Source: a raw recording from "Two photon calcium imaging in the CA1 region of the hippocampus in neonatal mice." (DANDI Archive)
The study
The authors use two-photon calcium imaging of hippocampal area CA1 in awake, head-fixed mouse pups aged 5 to 12 days, usually recording spontaneous movements at the same time. They ask how pyramidal cell and interneuron activity relates to the pup's movements, and whether this changes with age.

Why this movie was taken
It is one of many spontaneous-activity recordings and was not chosen for what it shows, so it may be uneventful. Wild-type pup, postnatal day 9, unanaesthetised, CA1 pyramidal cell layer. GCaMP6s, from a virus injected into the ventricle at birth, is expressed in pyramidal cells and interneurons; brightening reports a calcium rise. No marker separates the two cell types. One grey panel, nominally 1 µm per pixel. The clip is 216 frames over 59.75 s, about 0.28 s apart, each the average of 3 raw frames, so faster changes are blurred. It is a short excerpt (raw frames 6749-7396 of 12500). The authors corrected motion, but body movements can still shift the focal plane. Edges trimmed, lightly smoothed, fixed contrast, no bleaching correction stated. No stimulus. Logged movements: long movement at 9.7-14.5 s; twitches at 0.0, 2.8, 7.9, 21.3, 24.8, 30.0, 33.5, 36.1, 39.6, 43.7, 46.5, 49.4, 53.9 and 58.4 s.

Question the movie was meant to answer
Which cells change in brightness, when, and does this bear any relation in time to the pup's movements?

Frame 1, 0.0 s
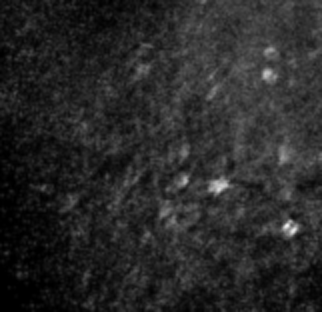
This is the pyramidal layer of CA1 in an awake nine-day-old mouse, where densely packed pyramidal cells receive excitation from CA3 and entorhinal cortex and a sparser set of interneurons regulates them. When a neuron fires, calcium enters through voltage-gated channels and GCaMP6s brightens, then fades over a second or more, so each transient outlasts the spikes behind it. From other work, pups' twitches and longer movements send sensory feedback that often drives bursts in early CA1, and this coupling weakens as local inhibition matures, around this age. The recording asks whether cells here light up after the logged movements.

At this moment the network looks mostly quiet: only a handful of somata stand out from a dim, diffuse haze of neuropil and out-of-focus cells. The brightest are an angular soma near the centre, with short tapering extensions, a compact soma with a darker interior, probably its indicator-poor nucleus, and a neighbouring pair of round cells. The angular one could be an interneuron, but shape alone cannot settle that. Faint oblique streaks are probably neurites. A twitch is logged at this very instant, but one frame cannot separate a calcium rise from high resting indicator, so these cells may simply express more GCaMP6s.

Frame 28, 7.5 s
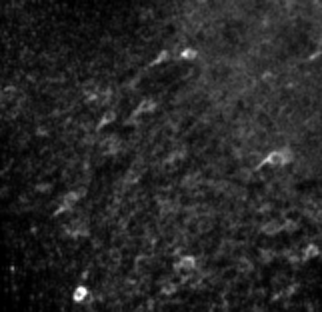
CA1 is firing in a sparse relay, with different small sets of neurons taking turns. The angular soma and the compact one that stood out at the start fade within about 2 s, so their brightness was mostly a decaying calcium transient rather than simply high GCaMP6s expression, as I had suggested. As they fade, a soma near the centre and another below it flare by 1.4 s, probably after bursts of spikes. One of the paired round cells peaks near 2.2 s, and all three then decay over the following seconds.

By 3.6 s, 0.8 s after the 2.8 s twitch, a loose group of ring-shaped somata lights up, fading largely by 5.0 s; this fits movement feedback, but one pairing proves little. A soma and its tapering process, and a slender elongated cell near the centre, peak around 5.8-6.1 s. Then a scattered new set brightens in place from 6.9 to 7.5 s, just before the logged 7.8 s twitch, so that twitch is unlikely to have driven it. Their parallel processes look like pyramidal apical dendrites. The surrounding tissue keeps the same fine texture, so firing explains this set better than a focal shift.

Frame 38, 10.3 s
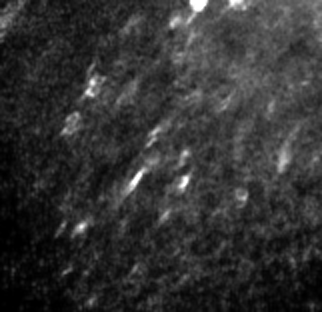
CA1 starts a large recruitment as the long movement begins, although the moving tissue blurs the cells taking part. Earlier, the scattered somata of 7.5 s nearly vanish at 8.1 s, along with the dark oval, in a single blurred view. The ring-shaped soma near the field's edge partly reappears at 8.3 s and then fades, so displacement around the 7.8 s twitch, rather than sudden silence, explains its brief loss. By 8.3-8.6 s another ring-shaped soma and several slender profiles are bright, a modest response 0.5-0.8 s after that twitch that dims by 9.4 s.

A few somata stand out by 9.4 s, and a very bright cell appears at the border, both before the long movement logged from 9.7 s. By 10.0 s, 0.3 s after its onset, the slender elongated cell and the central soma rise from near background to intense, in the places where they flared around 6 s and 1.4 s. By 10.3 s many other somata have joined them. These familiar positions favour a calcium rise over cells arriving from another depth, though displacement may have brought some of the other profiles into the plane.

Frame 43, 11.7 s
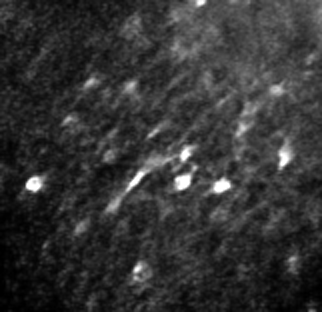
CA1 neurons are probably firing during the long movement, recruited one after another rather than in a single synchronous burst. The best candidate is an isolated soma that is a faint ring at 10.8 s, bright by 11.1 s and intense by 11.4 s. It brightens in place, at a pace that fits GCaMP6s reporting a burst of spikes, about 1.1 to 1.7 s after movement onset. A second soma, beside the central pair, flares between 11.4 and 11.7 s, while one of the pair and a tapered cell farther along the layer strengthen more gradually.

Other cells go the opposite way: two somata bright at 10.6 s dim over the next second, and a small ring-shaped cell fades away. Most profiles now hold their positions, so gross displacement is less of a problem than at 10.3 s. Yet a bent process, probably a dendrite, comes into view over a longer stretch as others fade, so slow axial drift may contribute. Sensory feedback could drive the staggered rises, but timing alone cannot prove it.

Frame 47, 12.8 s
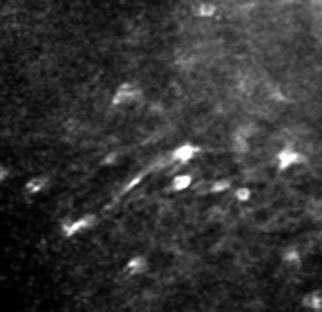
The pup is still in its long movement, and CA1 shows a mixture of probable firing and tissue displacement. The strongest firing candidate is an elongated cell in line with the bent process: bright early in the movement, it is dim at 11.7-12.0 s, then bright again by 12.2 s and intense by 12.5 s, perhaps a second burst. The whole field is displaced at 12.0 s, so part of this dip may be focal. The lower cell of the central pair stays steadily bright. A small ring-shaped soma near that pair emerges at 12.2 s and is crisp by 12.5 s, either because calcium rose in its cytoplasm or because it entered the plane.

By 12.8 s displacement is harder to dismiss. The elongated cell gains a forked end, the upper central cell and the tapered one broaden into angular bodies with short processes, and the faint somata farther along the layer vanish or change outline together. The isolated soma I favoured as a spike burst drops from intense to a dim, broken ring, mostly between 12.5 and 12.8 s. That is abrupt for GCaMP6s decay, so its earlier rise may also be partly axial motion.

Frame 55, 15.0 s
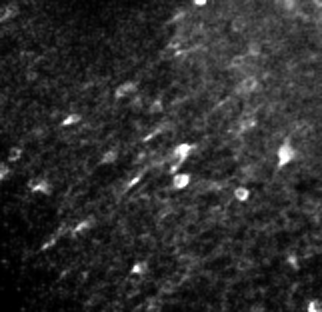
As the long movement ends (logged to 14.5 s), CA1 seems to be winding down rather than firing a closing burst. The central pair and the tapered cell stay bright and in place as the tissue settles. The lower central soma was near background just before the movement, so raised calcium explains it better than strong GCaMP6s expression. The upper central cell dims modestly from about 14.2 s. The forked elongated cell loses about half its brightness earlier, between 13.6 and 14.2 s, while the tissue is still moving, so slower spiking and a focal change may both contribute.

The plane still shifted early on: by 13.1 s the upper cell's bent process is largely lost and a stout one, probably a dendrite, appears toward its neighbour. A ring-shaped soma with a fine process emerges by 13.6 s, is clearest at 13.9 s, then weakens, possibly a small transient.

Around the movement's end, between 14.2 and 14.7 s, a compact soma appears and persists, but fine neurites and another ring sharpen alongside it, so refocusing is as likely as firing.

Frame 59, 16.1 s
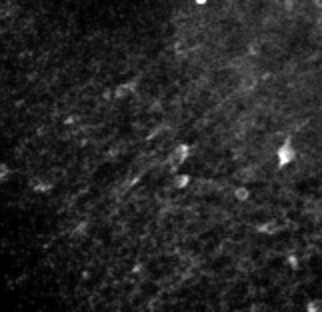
CA1 is quietening in the second or so after the long movement, probably because spiking has dropped and neurons are clearing calcium. Most bright cells dim together but gradually and in place: the elongated profiles, the small outlying somata and the central pair. The field's extra light falls with a time constant of about 0.9 s, in keeping with GCaMP6s decay after firing stops. The pair's fading makes strong GCaMP6s expression alone a poor explanation for its earlier brightness. The tapered cell hardly dims, so it may still be firing, or it may be so bright that the fixed display range hides its early decline.

The fine tissue texture is steady by now, so focal change adds little to the decline. The lower central cell is now bright mainly on one side, and the upper one shows a dim interior as its stout process weakens. The ring-shaped soma beside them holds until about 15.6 s, then loses about half its brightness by 16.1 s, much as its neighbours do.

Against the trend, an irregular soma emerges at 15.8 s and strengthens by 16.1 s. With no movement logged since 14.5 s, this could be a separate spontaneous transient or a cell drifting into focus.

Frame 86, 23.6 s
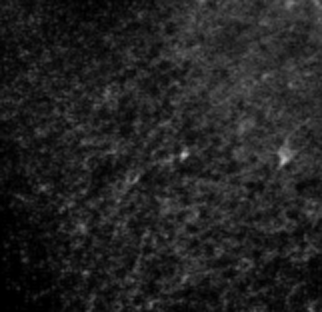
CA1 keeps activating small, changing groups of neurons through the pause in logged movement, so it probably does not need movement to drive each event. After the central pair fades to faint outlines, a ring-shaped soma lights up at 17.2 s. It dims at 18.6 s as several neighbours brighten, together with separate cells lower in the field. These are 2.7-4.1 s after the long movement, and most are gone by 20.0 s. Another scattered set, including one intense ring, is visible at 21.1 s, just before the logged 21.3 s twitch, so that twitch cannot explain it. Internally generated CA3 or entorhinal input is plausible.

The twitch is then followed by this interval's largest event: overall calcium signal peaks at 22.0 s, 0.7 s later. At least two of its somata began brightening at 21.1 s and peak by 21.7 s, so a burst already under way is probably prolonged. Displacement at 21.4-21.7 s obscures which cells joined, but they fade in place by 23.1 s.

The tapered cell fades steadily from 16.7 to about 20 s, as calcium clears, so high GCaMP6s expression alone no longer explains its brightness. It rises modestly again from 22.5 to 23.6 s, alongside the upper central cell. Elsewhere the network is now quiet.

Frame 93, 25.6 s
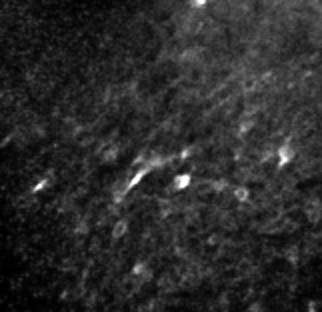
CA1 is probably answering the 24.8 s twitch with a burst of recruitment, the clearest pairing with movement so far. The network stays quiet through 24.2 s, while the tapered cell and the upper central cell dim. By 25.0 s, about 0.2 s after the logged twitch, an elongated cell and its curved process, a compact central soma and a cell at the field's border have brightened. The first two intensify in place by 25.3 s and stay bright at 25.6 s, a rise that fits GCaMP6s reporting several spikes. The tapered cell strengthens by 25.6 s without shifting, so the tissue there is fairly stable.

Not every change is firing. Fine tissue texture blurs at 25.0 s, and some rings and a crescent-shaped soma change or appear within single frames, suggesting axial motion. A small soma at the elongated cell's lower end lights up at 24.5 s, before the twitch, so spontaneous input may have begun the event. Sensory feedback remains the likeliest main driver.

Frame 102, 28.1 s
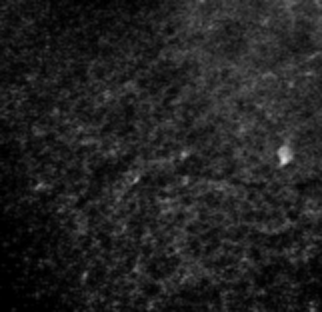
CA1 is ending the burst that followed the 24.8 s twitch, as firing probably stops and neurons clear their calcium. The elongated cell, the compact central soma and the outlying slender profile dim in place from about 26.4 s and are nearly lost in the haze by 28.1 s. Fading over 1-2 s without displacement fits GCaMP6s decay, and strengthens the case that their rise was real firing.

Recruitment continued at first: a soma beside the compact cell and one lower in the field brighten by 26.1 s, and the small soma above the compact cell by 26.4 s, 1.3-1.6 s after the twitch. Recurrent or continuing CA3 and entorhinal input could explain this lag better than direct feedback alone, though slow indicator kinetics also contribute.

The tapered cell outlasts the others: it holds its brightness until about 27.5 s, then declines steadily through 28.1 s as its process fades. The tissue texture does not change, so this is probably calcium clearance after longer firing rather than a focal shift; the fixed display range may also hide its earliest decline.

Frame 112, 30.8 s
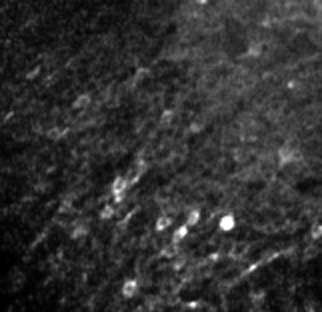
CA1 probably responds to the 30.0 s twitch with its widest recruitment to a single twitch so far, though movement of the tissue probably exaggerates it. The best evidence is a ring-shaped soma in line with a fine process: it is already faint at 28.9-29.5 s, then bright by 30.3 s and still bright at 30.8 s in nearly the same place, as expected if calcium fills its cytoplasm around an indicator-poor nucleus. By 30.8 s a cluster of somata, one intense, and a long straight neurite, possibly a dendrite, have also lit up. These follow the twitch by 0.3-0.8 s, compatible with sensory feedback spreading through CA3 or entorhinal input.

The plane did shift, however. The tapered cell becomes a diffuse, angular patch from 29.5 s, and fine texture blurs at 30.0-30.6 s, then sharpens. Many cells emerging together as focus returns could therefore be partly refocusing; persistence and slow decay would favour firing.

Before the twitch, a compact soma beside the tapered cell and a few other cells light up at 28.9 s and fade by about 30.0 s while the tissue texture is steady, so that event is probably firing with another cause.

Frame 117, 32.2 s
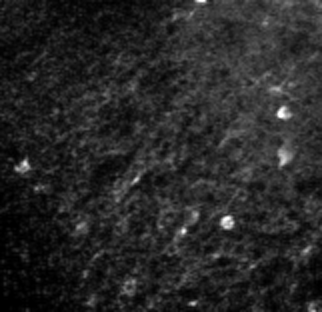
CA1 is winding down the burst that followed the 30.0 s twitch, while a few other neurons probably begin to fire. The cluster passes the test I set: its somata peak around 31.1 s, then dim in place over about a second, as expected when spiking slows and calcium is cleared. This makes refocusing alone a poor explanation for their rise. The most intense soma stays bright until 31.7 s, then dims enough to show its mottled interior, so it probably fired more strongly or for longer.

Recruitment is staggered. An elongated cell nearer the tapered one brightens by 31.1 s and fades by 32.2 s. At 32.0 s, two compact somata on opposite sides of the field appear, and the tapered cell brightens and regains its pointed end. These come 2 s after the twitch, with no new movement logged, so continuing or internally generated input is likelier than direct feedback. The tissue texture holds steady as they appear, so firing is likelier than a focal shift.

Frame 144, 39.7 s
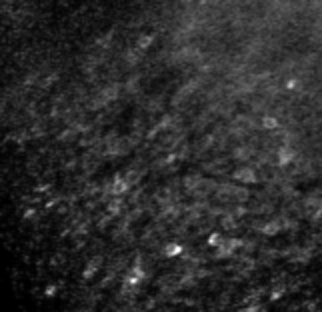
CA1 is probably recruiting different small groups of neurons after successive twitches, with near silence between them. By 33.3 s the earlier burst has faded; the intense soma and the compact one near the tapered cell persist as dim outlines in place, as expected for calcium clearance.

The 33.5 s twitch blurs the tissue without brightening it. Scattered compact somata then light up at 34.2-34.5 s, 0.7-1.0 s later, and most are gone by 36.1 s. The lower central cell joins only at 35.0 s, which suits continuing network input better than direct feedback. The next twitch follows the same order: blur at 36.1 s, then two neighbouring somata and a cell with several branching processes, possibly an interneuron, brighten at 37.0-37.5 s, 0.9-1.4 s later. All three dim in place by 38.4 s, consistent with GCaMP6s decay. These delays suit sensory feedback.

The next event differs. One of those somata, still ring-shaped, brightens again at 39.2 s and overall calcium signal begins to climb, about 0.4 s before the 39.6 s twitch and in steady tissue, so some firing precedes the movement. More profiles appear by 39.7 s, amid softened texture.

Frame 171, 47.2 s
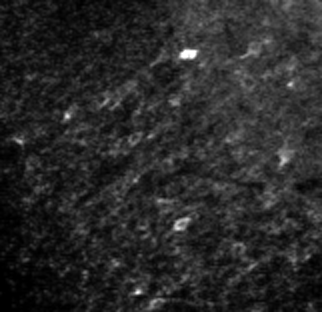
CA1 probably answers the 39.6 s twitch with broad recruitment built on firing already under way, then returns to small groups around the next two. A round soma turns from dark to bright by 40.0 s, 0.4 s after the twitch, when overall calcium signal peaks. Other somata follow by 40.6 s, and the elongated cell peaks later, at 41.1 s. Most dim in place by 42.2 s and are nearly lost by 43.4 s, as expected when firing stops and calcium is cleared.

A new group low in the field, including one intense soma, lights up as the 43.7 s twitch occurs. The elongated cell then brightens again in the same place from 44.2 s, peaks at 45.0 s and fades through 47.2 s, the strongest sign of repeated recruitment. Cells near the field's edge brighten at 45.6 s and a compact cell with a short process at 45.9 s. Both precede the 46.5 s twitch in steady tissue, so that twitch cannot explain them.

An intense soma lights up by 47.0 s and a separate ring-shaped one by 47.2 s, 0.5-0.7 s after the 46.5 s twitch, and the tapered cell has recovered. These delays fit feedback, though refocusing remains possible.

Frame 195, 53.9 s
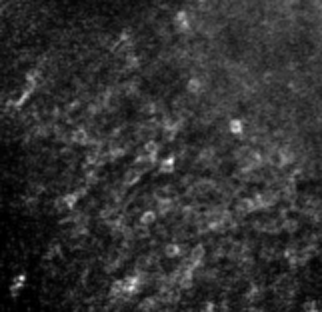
CA1 probably answers one twitch with a small group, then recruits a broader set well before the next. The intense soma and the ring-shaped one dim in place by 48.4 s, which favours calcium clearance over the refocusing I allowed. The network is already nearly silent at 49.2 s. At 49.5 s, 0.1 s after a twitch, fine texture blurs without any brightening, so displacement alone does not make cells light up here.

A ring-shaped soma is bright by 50.0 s, 0.6 s after that twitch. A soma with a tapering process follows from 50.3 s, and a slender profile toward the field's edge from 50.6 s. These two hold position and dim by 51.7 s, and the soma has largely faded by 52.8 s, consistent with firing followed by GCaMP6s decay.

The elongated cell lights up by 52.2 s, 1.7 s before the next twitch, and several ring-shaped or compact somata by 52.8 s. Overall calcium signal climbs until 53.4 s with little change in texture, so this is probably firing that feedback cannot explain; internal input, or a drive shared with the motor system, is plausible. By 53.9 s, as that twitch occurs, these cells have weakened and many other somata appear; refocusing may add to this later set.

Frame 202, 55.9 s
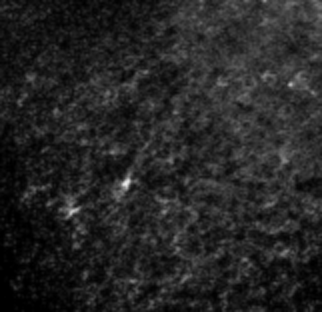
CA1 probably adds a staggered burst after the 53.9 s twitch to activity already under way, then falls nearly quiet within two seconds. The best evidence is a small group near the field's edge: a triangular soma brightens by 54.2 s, while a ring-shaped neighbour and a compact soma peak around 54.5 s. All three then dim in place through 55.6 s, as expected when firing stops and neurons clear calcium. Delays of 0.3-0.6 s suit sensory feedback, although the wider rise in calcium began before the twitch.

Recruitment moves on: a tapered soma and neighbours stand out at 54.5 s, then a cell with forked processes and a long neurite is intense by 55.0 s. It fades slowly and outlasts the rest, perhaps after a longer burst; its form does not settle whether it is an interneuron.

The square soma, bright since 53.9 s, falls below half by 54.7-55.0 s and is faint by 55.6 s, a smooth decline that fits GCaMP6s decay even though texture softens briefly at 54.7 s. At 55.9 s the triangular soma gives way to an oblique profile, probably a small shift.

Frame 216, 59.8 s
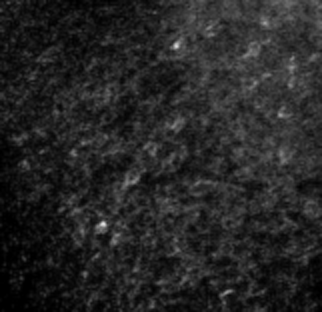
CA1 probably fires its broadest burst of this interval before the next twitch, so that twitch's feedback cannot have started it. The cell with the long neurite and the forked soma near it fade by 57.2 s, while an elongated soma and its neighbouring process at the field's edge are already faintly visible. By 57.8 s, 0.6 s before the logged 58.4 s twitch, both are bright, together with an intense ring, a compact soma and scattered others. The ring and compact soma dim in place through 59.8 s, as expected for GCaMP6s decay. Internally generated input, or a drive shared with the motor system, is plausible.

By 58.9-59.2 s, 0.5-0.8 s after the twitch, a different, smaller set appears, including a branched soma, and mostly dims by 59.8 s. This suits feedback, though refocusing may contribute.

Across the clip, 12 of the 14 larger peaks in overall calcium signal outside the long movement come 0.3-1.1 s after a twitch; randomly placed twitches would give about three or four. Chance is therefore a poor explanation for the coupling. Yet some bursts begin before their twitch, so feedback cannot be the only drive.

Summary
In CA1 of this nine-day-old pup, small, changing groups of neurons fire against a mostly quiet background. Spikes admit calcium, GCaMP6s brightens, and the signal fades with a time constant of about 1 s as calcium is cleared. The largest recruitment starts within 0.3-0.6 s of the long movement (9.7-14.5 s), and more neurons join at staggered times while the tissue shifts. The central pair and the tapered cell stay bright as the tissue settles, then the pair fades by about 17 s. Small groups also light up without a preceding twitch, as at 17-19, 28.9 and 45.6 s. Most larger events follow a twitch: calcium peaks at 3.6, 8.6, 22.0, 25.6, 31.1, 34.5, 37.0, 40.0, 44.2, 47.2, 50.0 and 54.2 s, then fades in place. Some of these, at 22.0, 40.0 and 54.2 s, begin to build before the twitch, and the 57.8 s burst precedes its twitch altogether. Activity is dimming at 59.8 s. Sensory feedback probably contributes, alongside internally generated input. In neonatal rats, entorhinal neurons fire before CA1 in early sharp waves (PMC11082381), and somatosensory stimulation can evoke these waves (PMC10217913).

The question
Yes for this clip, with limits. Changing sets of cells brighten, including the elongated cell, the central pair, the tapered cell and many ring-shaped somata, and their activity is related in time to movement. Of the 14 larger calcium peaks outside the long movement, 12 come 0.3-1.1 s after a twitch, where shifted twitch times give three or four on average. About 40% of individual cell onsets fall within 1 s after a twitch, against 25% expected. The 25.0-25.6 s event shows this best, rising from silence. The coupling is not exclusive: cells are bright before the next twitch at 7.5, 21.1, 52.8 and 57.8 s. Focal shifts, clearest at 8.1 s and through the long movement, hide or mimic some cells. Yet blurred frames at 33.6, 36.1 and 49.5 s bring no brightening, so displacement alone does not explain the rises. One minute from one pup cannot establish cause.

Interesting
1. Many of the same cells are bright at 12.8 and 25.6 s: the lower central soma, the elongated cell, the tapered cell, a ring-shaped soma and outlying profiles. This overlap (spatial correlation 0.67) is stronger than between other separate events. The fine tissue texture at 25.6 s matches that at other times when most of these cells are dim, so revisiting one focal plane is unlikely. It could be an ensemble recruited by both movement types. Confidence: high for the overlap, moderate for an ensemble. Volumetric imaging with a static red marker could test it.

2. The 57.8 s set begins to brighten by 57.2 s, about 1.2 s before its twitch, and the 52.2-53.4 s set also leads its twitch. CA1 and motor circuits may share a drive, or the bursts may be internally generated. Confidence: high that they came first, low on cause. Faster imaging with muscle recordings, and blocking sensory feedback, would help.

3. The tapered cell stays bright longer than its neighbours after the long movement and after the 24.8 s twitch. After the long movement, once it starts to fade, it does so at the same rate as the lower central soma (about 1 s), so longer firing is likelier than slow calcium clearance, though display saturation may lengthen its plateau. It might be an interneuron. Confidence: moderate for longer firing, low for cell type. An interneuron marker and targeted electrical recording could decide.

